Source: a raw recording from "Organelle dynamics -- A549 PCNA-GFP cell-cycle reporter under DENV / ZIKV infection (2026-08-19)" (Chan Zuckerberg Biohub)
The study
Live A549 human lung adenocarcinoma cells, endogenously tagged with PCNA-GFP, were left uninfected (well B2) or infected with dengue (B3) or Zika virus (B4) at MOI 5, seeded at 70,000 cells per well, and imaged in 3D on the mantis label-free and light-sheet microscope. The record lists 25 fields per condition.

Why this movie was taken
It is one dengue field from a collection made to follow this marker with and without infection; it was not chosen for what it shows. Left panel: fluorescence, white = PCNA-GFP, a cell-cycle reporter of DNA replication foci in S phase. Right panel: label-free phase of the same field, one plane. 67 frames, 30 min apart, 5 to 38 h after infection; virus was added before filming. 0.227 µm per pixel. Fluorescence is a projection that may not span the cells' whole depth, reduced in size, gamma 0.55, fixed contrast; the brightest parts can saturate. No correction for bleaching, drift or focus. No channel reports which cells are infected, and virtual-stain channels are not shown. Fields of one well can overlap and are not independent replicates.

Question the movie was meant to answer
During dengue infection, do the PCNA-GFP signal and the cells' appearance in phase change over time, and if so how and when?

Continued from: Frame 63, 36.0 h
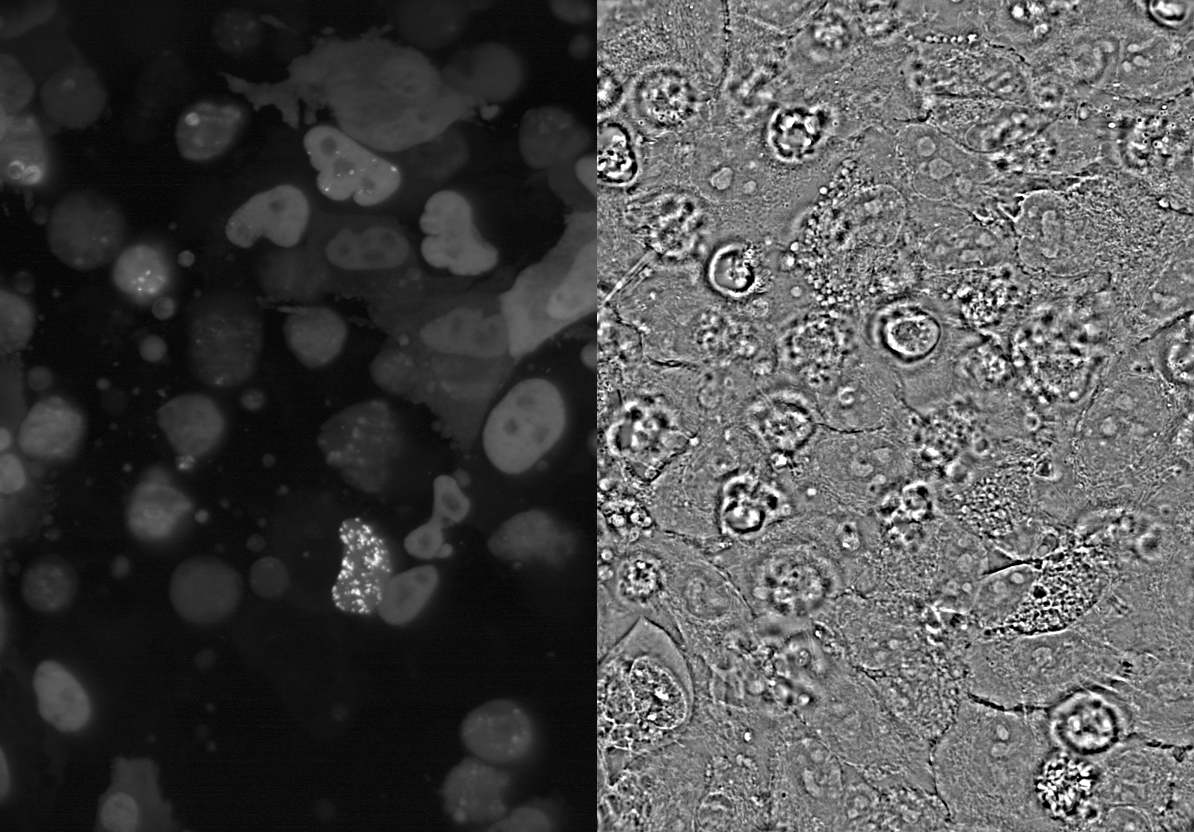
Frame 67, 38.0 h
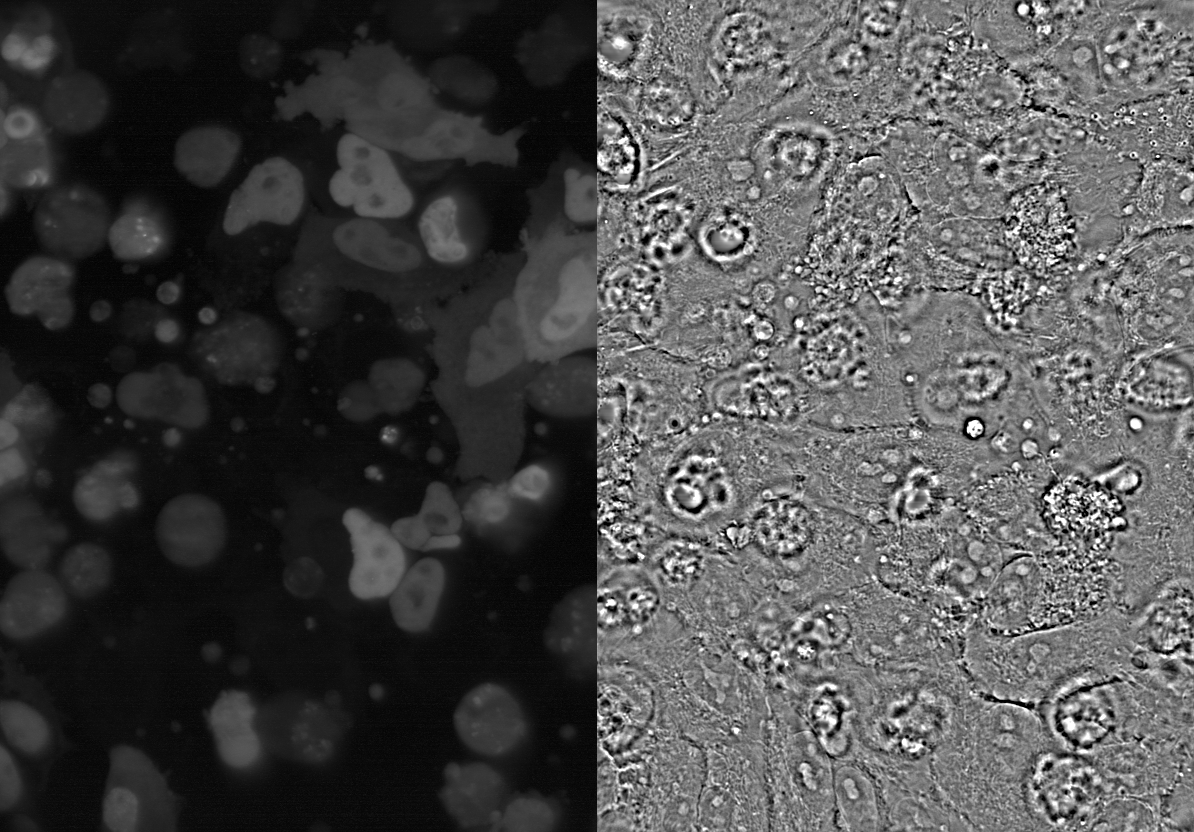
Replication has wound down among the surviving labelled cells, while cells that had left S phase keep dying. The lower-central nucleus gathers PCNA into fewer, larger foci through 37.0 h, keeps a few spots at 37.5 h and is smooth by 38.0 h, as expected when PCNA unloads at the end of S phase. It first showed foci near 15 h, so its S phase took about 23 h. The lobed upper-central nucleus loses its last spots by 36.5 h and stays intact, probably in G2.

Two smooth right-hand nuclei condense by 37.5 h. The deeply lobed one shrinks and mottles as its cytoplasm contracts; the large oval one flattens, then becomes bright, uneven bodies within a blebbing cell, suggesting apoptosis. They had finished S phase near 23 and 19 h, so they sat undivided for about 14.5 and 18.5 h and probably died in a prolonged G2. The bean-shaped nucleus left of them has also stayed smooth and undivided since about 23.5 h. The central rounded body becomes lobed without rebuilding a nucleus, making recovery less likely.

Several spread cells retain much cytoplasmic PCNA despite visible nuclei; two are the daughters of the 32.5 h division, so slow reimport after mitosis is likely, and similar cells occur in uninfected fields. No intact nucleus now has clear S-phase foci, against roughly half at 5 h. Uninfected fields still have such nuclei at 38 h, so dengue fits this loss, but infected cells are unmarked and those fields are sparser.

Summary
PCNA clamps polymerases to DNA, so foci mark S phase and a smooth nucleus marks G1 or G2; at mitosis PCNA spreads through the cell. Dengue replicates in the cytoplasm, so any effect on PCNA would be indirect.

At 5 h roughly half of the clear nuclei had foci. Until about 12 h, cells left S phase, rounded after about 1 to 2 h of visible G2 and divided, while G1 nuclei loaded PCNA. The first clear death followed at 13.5 to 15 h, when a central cell contracted, blebbed and fragmented. From 17.5 h, and faster from 22.5 to 24.5 h, cells with foci and cells with smooth nuclei condensed, many breaking into PCNA-containing bodies, probably by apoptosis. Survivors still divided at 20.5, 27, 32.5 and 34.5 h, and unlabelled cells at about 28 and 29 h, so mitosis was never closed. Some late products died, while others respread. The last clear S-phase nucleus became smooth by 38 h, when rounded, blebbed remains filled much of the field.

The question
Yes for this field. Foci are common at 5 and 13.5 h, fewer at 22.5 h, confined to a few nuclei at 29 h and absent from intact nuclei at 38 h. In phase, rough or rounded material covers about 5% of the field until 17.5 h, 9% at 19.5 h and 24% by 26.5 h, then stays near that level. Foci are lost by two routes, ordinary completion of S phase (19 h, 36 to 38 h) and death of focus-bearing cells (17.5 h, 23.5 h), without enough new S entry to replace them.

A second dengue field shows the same rise in rounding, though it keeps a few textured nuclei at 38 h. Three uninfected fields stay at or below about 5% throughout and still have focus-bearing nuclei at 38 h; one Zika field reaches 15% only by 32 h. Dengue is therefore the likely cause of the death. It is not proven cell by cell: infected cells are unmarked, there is one well per condition, and the uninfected fields hold fewer cells, so crowding is not matched.

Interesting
1. Three nuclei that finished S phase between about 19 and 23.5 h never divided: two died near 37.5 h after 14.5 to 18.5 h, and one was still smooth at 38 h. Others divided after 3 to 7 h. This could be a G2 checkpoint or cell-cycle exit. Confidence that they stayed undivided is high, that dengue did it low, because uninfected cells also take about 2.5 to 9 h in G2 and some are undivided when filming ends. S phase itself does not look slowed: 13.5 to 23 h here against about 14 to 25 h uninfected. Track many cells per well and stain cyclin B1 and γH2AX.

2. Some mitoses end badly. A division near 9 h left three small nuclei beside a PCNA-filled body with no visible nucleus, which rounded up at 20 h and faded by 24.5 h; the blebbed daughters from 27 h collapsed by 33.5 h. Dengue infection reduces several nucleoporins by 24 h in other cells (PMC7354628), so nuclear reassembly or import might suffer, but the first case is early and other daughters rebuilt nuclei within 1 to 5 h. Spread cells with cytoplasmic PCNA are also common without infection. Confidence is low. Test with an import reporter, a lamin marker and viral-antigen staining.

3. Flat cells without detectable PCNA-GFP persist among dead labelled ones at 38 h, and several divided late. Two flat cells filled with dark vacuoles at 32 to 33 h and 33.5 to 37 h, kept intact nuclei, and one largely cleared them. Zika-induced vacuoles are a sign of paraptosis in neural progenitors (PMC9555206), but these cells did not die on film and a vacuolated cell occurs in an uninfected field. Confidence is low. Compare survival and vacuoles by label, antigen and light dose.

